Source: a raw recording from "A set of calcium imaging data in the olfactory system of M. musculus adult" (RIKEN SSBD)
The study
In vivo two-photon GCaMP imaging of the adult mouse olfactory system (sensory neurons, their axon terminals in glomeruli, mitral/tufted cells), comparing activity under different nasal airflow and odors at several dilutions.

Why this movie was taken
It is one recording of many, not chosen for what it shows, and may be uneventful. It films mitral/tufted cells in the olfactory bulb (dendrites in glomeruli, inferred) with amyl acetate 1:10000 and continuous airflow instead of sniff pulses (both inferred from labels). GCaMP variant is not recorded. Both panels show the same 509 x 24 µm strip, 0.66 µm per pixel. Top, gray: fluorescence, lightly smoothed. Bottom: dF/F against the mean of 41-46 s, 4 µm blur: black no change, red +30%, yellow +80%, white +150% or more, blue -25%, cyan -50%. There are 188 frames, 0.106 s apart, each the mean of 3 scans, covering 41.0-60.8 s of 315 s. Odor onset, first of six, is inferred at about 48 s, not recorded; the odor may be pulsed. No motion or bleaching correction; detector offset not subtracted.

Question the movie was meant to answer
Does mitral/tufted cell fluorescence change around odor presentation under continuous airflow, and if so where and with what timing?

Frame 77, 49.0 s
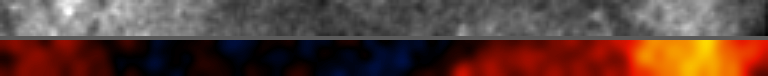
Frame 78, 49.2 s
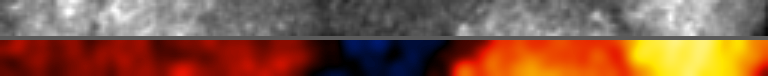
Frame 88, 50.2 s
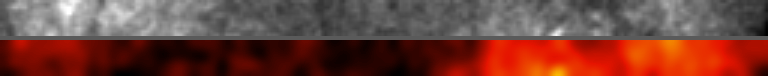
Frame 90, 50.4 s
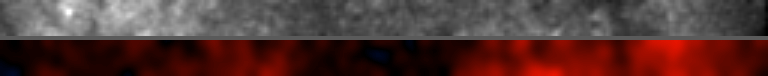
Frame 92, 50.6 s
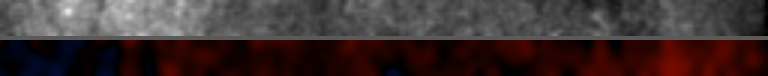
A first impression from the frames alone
Odor-linked activity comes in two waves although airflow is labelled continuous. Seen: the far-end groups and the first stretch rise from 49.0-49.2 s, dip at about 49.6-49.7 s, recover by 49.8-50.0 s, then decay with no comparable third wave. The strongest glomerulus moves from 93% to 62% to 89%. Inference: something with a period near 0.5-0.6 s still patterns the response without imposed sniff pulses. Candidates are pulsed odor delivery, residual breathing or pressure, or a bulb rhythm started by odor. The spacing resembles that reported in the notes for the periodic-airflow sister movie, which favors a shared external or respiratory cause.

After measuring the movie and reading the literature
Two odor waves probably reflect two odor pulses
In one odor presentation under airflow labelled continuous, three of three strongly responding stretches of mouse olfactory bulb brighten twice about 0.57 s apart, the same spacing as in the pulsed-airflow sister recording, so the likeliest but untested cause is that the odor itself arrived in two pulses.

The tests that would settle the cause - odor detector, nasal pressure, sensory terminals, the other five presentations - cannot be run on this file. What follows rests on one odor presentation.

When amyl acetate arrives, mitral/tufted dendrites respond twice, although airflow is labelled continuous. The strongest far-end glomerulus peaks at 49.25 s, falls by a third by 49.55 s and recovers at 49.83 s. Three of three regions named by the reader do this, 0.55-0.58 s apart, with no third wave. Of 14 responding strips, 10 exceed every quiet-window contrast; all six at the far end do, while the first stretch is marginal. One near-end region has a shallow dip with a longer interval, 0.79 s, and the region between responders rises during the dip, which rules out a laser dip. Lateral shifts are negligible. Three-scan averaging and blur would smooth two waves, not create them. The observation stands.

The sister movie, same strip with periodic airflow, also shows two waves, 0.54-0.57 s apart, ending at about the same time. Outside the odor it oscillates at 1.65-1.70 Hz, about 11% across the strip; the continuous movie has at most 1.5%, and an injected 3% rhythm would have been found. E, D and B keep their order through first peak, trough and second peak, as if the input came twice. Estimated drive correlates 0.85-0.95 between movies after a one-frame shift.

The likeliest account is odor gated in two pulses into a steady stream (about 55%). This is inferred; the record says only that the odor may be pulsed. Two results count against confidence. In the periodic movie the near-end region has strong odor waves with almost no baseline rhythm, so a quiet baseline does not prove steady flow. And scaling from that movie, residual flow should give a visible baseline swing only in E (25.9% predicted, 5.8% seen) and weakly in D; B and A cannot tell. Residual flow therefore stays at about 17%, valve transients at 14%, a bulb rhythm or delayed inhibition at 12%.

The reader named pulsed delivery among three causes and favored a shared external or respiratory one; the matching interval supports a shared external cause without proving it.

The biology is expected. Mitral/tufted cells follow odor pulses from 2 to 20 Hz (PMC9145232), and continuous odorless flow in rats produced no slow bulb rhythm (PMC3027679). If the odor was pulsed, little is new. The probable source, Iwata et al. 2017, was found only as a citation; its figure 7 or S7 may contain this recording. Until stimulus traces are seen, the two waves should not be read as an internal rhythm.

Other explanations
1. Residual breathing or imperfectly steady flow (about 17%, raised after). FOR: interval near the pump period (1.65 Hz = 0.61 s); region A shows that odor waves can exist without a baseline rhythm; B and A cannot exclude it. AGAINST: E predicts 25.9% baseline swing, 5.8% seen; D 11.2 vs 6.7. The scaling assumes odor and airflow responses scale together.
2. Valve opening/closing or pressure transient giving onset and offset bumps (about 14%). FOR: only two bumps, at start and near the end. AGAINST: must match the sniff interval and repeat the glomerular order by chance. Not excluded.
3. Odor-triggered bulb rhythm or delayed inhibition (about 12%). FOR: no baseline rhythm; C highest when neighbours dip. AGAINST: matching interval, two cycles only, conserved lags. Not excluded.
4. Imaging artefact (about 2%). A laser or gain dip would dim C, which rises instead; shifts at most 0.2 px; troughs staggered. Axial motion not measured. Averaging 3 scans (0.106 s frames) and the 4 um blur smooth signals and cannot split one rise; aliasing of a heartbeat or other fast movement should also appear outside the odor, and no such rhythm was found. The excerpt cannot create the dip but removes the other five trials.

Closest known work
Nearest: PMC9145232 (passages opened): mouse M/T cells follow odor pulses delivered at 2 to 20 Hz. Same: M/T output follows odor pulses at a rate near this one (2 Hz vs about 1.8 Hz). Differs: electrophysiology in naturally breathing mice, known odor waveform. What is left as new if the odor was pulsed: only glomerular imaging of it under flow labelled continuous, one trial.
PMC3027679 (passages opened): in tracheotomized rats, continuous deodorized nasal flow at 200-800 ml/min never induced the slow LFP rhythm. Same: no rhythm under continuous flow. Differs: rat, LFP, no odor pulse test.
PMC7378796 (passages opened): sniff-locking visible in GCaMP6f signals of sensory neurons and M/T cells. Differs: rhythmic airflow.
PMC6597857 (passages opened): artificial inhalation with two-photon imaging of bulb cell types. Differs: isolated inhalations.
PMC8127944 (passages opened): M/T glomerular activity correlated with fluctuating plumes. Differs: wide-field, natural plumes.
PMC13330860 (passages opened): theta after single sniffs in human bulb. Lead for the intrinsic-rhythm rival only.

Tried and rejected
Lateral motion, saturation and strip-wide dimming. Single adapting odor step. A continuing rhythm in the continuous movie: none found, though the same fit finds 1.65-1.70 Hz in the periodic movie in B, C, D and E, not A, and injected rhythms of 3-6% or more are detected; at 1-4% in single regions detection is only 0.43-0.82. My first claim that a 30% dip must predict a visible baseline swing was too broad: it holds for E, weakly for D, not for B or A. Periodograms gave scattered slow peaks differing between regions. Phase correlation at frame 78 failed (84 px jump) and was discarded after viewing the frame. Source paper not found; searches exhausted.

